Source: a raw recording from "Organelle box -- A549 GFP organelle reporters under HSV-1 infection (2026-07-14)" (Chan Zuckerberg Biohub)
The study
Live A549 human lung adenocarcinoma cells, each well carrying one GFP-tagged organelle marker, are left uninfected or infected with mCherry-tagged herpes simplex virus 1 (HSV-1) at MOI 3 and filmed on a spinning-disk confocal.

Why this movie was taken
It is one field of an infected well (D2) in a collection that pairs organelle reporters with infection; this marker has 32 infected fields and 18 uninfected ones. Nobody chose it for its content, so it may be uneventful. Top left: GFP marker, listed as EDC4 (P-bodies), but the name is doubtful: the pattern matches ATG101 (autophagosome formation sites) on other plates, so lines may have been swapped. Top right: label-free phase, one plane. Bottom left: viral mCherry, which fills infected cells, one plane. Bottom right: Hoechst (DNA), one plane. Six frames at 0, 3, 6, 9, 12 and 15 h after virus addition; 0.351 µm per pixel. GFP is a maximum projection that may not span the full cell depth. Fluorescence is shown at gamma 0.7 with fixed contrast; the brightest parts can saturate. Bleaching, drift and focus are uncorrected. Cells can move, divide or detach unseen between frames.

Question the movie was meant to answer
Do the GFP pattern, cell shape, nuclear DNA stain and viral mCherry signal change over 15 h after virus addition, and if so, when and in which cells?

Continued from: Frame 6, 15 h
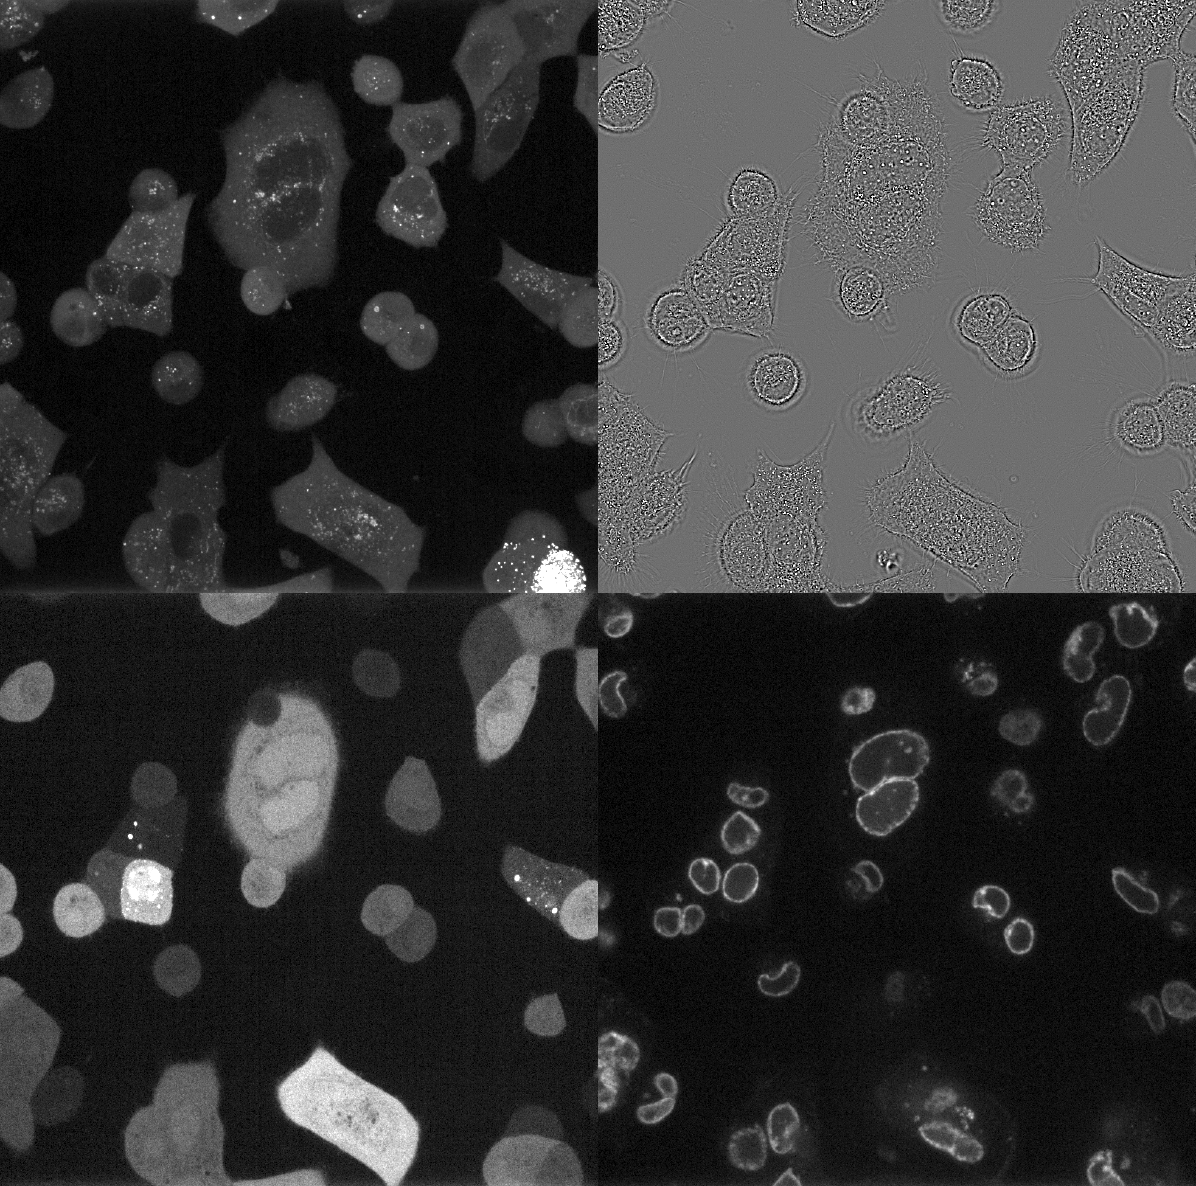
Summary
HSV-1 delivers its DNA to the nucleus, where viral expression and replication reshape the cell; that entry is known from other work, not seen here. At 0 h the A549 cells formed a flat, patchy sheet without detectable viral mCherry. By 3 h they had contracted and separated, with mCherry limited to a faint haze at the left edge. At 6 h a minority expressed mCherry clearly. Expression rose steeply by 9 h, reached most cells by 12 h, and was still starting in late cells at 15 h while the brightest early cells levelled off. Two neighbours, separate at 3 h, probably fused into the large central cell by 6 h. Nuclei began to hollow at 6 h. By 12-15 h about half had a Hoechst rim around a depleted interior, and some had accumulated mCherry, from 9 h in the central cell, consistent with replication compartments displacing chromatin. Many cells rounded, yet highly expressing cells stayed spread and a few contracted cells partly re-flattened. GFP puncta persisted in most cells, over a dimming cytoplasm. Few cells showed signs of death.

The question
The movie, read beside two other infected and three uninfected fields, answers most of this. Viral mCherry changes clearly: positive cells are evident from 6 h and predominate by 12 h, at unequal levels; uninfected fields stay at background. Nuclear DNA also changes clearly: hollow nuclei rise from none at 3 h to about a fifth at 6 h and over half at 12-15 h, including dim cells, and are virtually absent without virus. Cell shape changes earliest. Cover falls from 79% to 32% of this field with a steady number of nuclei, and also falls in both other infected fields, whereas uninfected cells spread to 68-87% by 15 h. Contraction therefore goes with exposure to virus, although inoculum effects are not separated from infection and many cells contract before visible mCherry. The GFP pattern is least certain. Resolved puncta fall to 8-9 per nucleus from 6 h in infected fields but to 13-17 by 15 h in uninfected ones, a gap that rounding may exaggerate. Cytoplasmic GFP dims in uninfected fields too, so part of that is probably bleaching. There is no general loss, and the marked accumulation at 12-15 h is confined to one pair of touching cells. The reporter's identity remains unresolved.

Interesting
1. Chromatin remodelling and mCherry output are loosely coupled. By 12-15 h several dim cells have fully hollow nuclei, while in the brightest elongated cell one bilobed nucleus is rim-stained from 6 h and its partner stayed textured at 9-12 h. Nuclei in one cytoplasm may be infected at different times. The dim hollow nuclei are certain; the textured one depends partly on focal plane. Image ICP8 or newly made viral DNA in full stacks, with and without a polymerase inhibitor.

2. GFP threads appear around nuclei in single cells from 9 h and vanish within 3 h. Similar threads occur in the other infected fields and were not evident by eye in the uninfected ones, but one thread-bearing cell here had little or no mCherry. Their link to infection is unproven; faster imaging with LC3 and ER markers would test it. Intense mCherry granules in a few cells also need co-staining for capsids, glycoproteins and LAMP1.

3. Saturated GFP bodies spread over two touching mCherry-positive cells at the lower edge at 12 h and form a dense mass over the dimmer one at 15 h. None of the five other fields examined shows this. Stalled autophagy, aggregation, overexpression or uptake from a cell beyond the edge are possible, and one case gives low confidence. Verify the line by sequencing the tag, and stain for p62, LC3 and DCP1A.

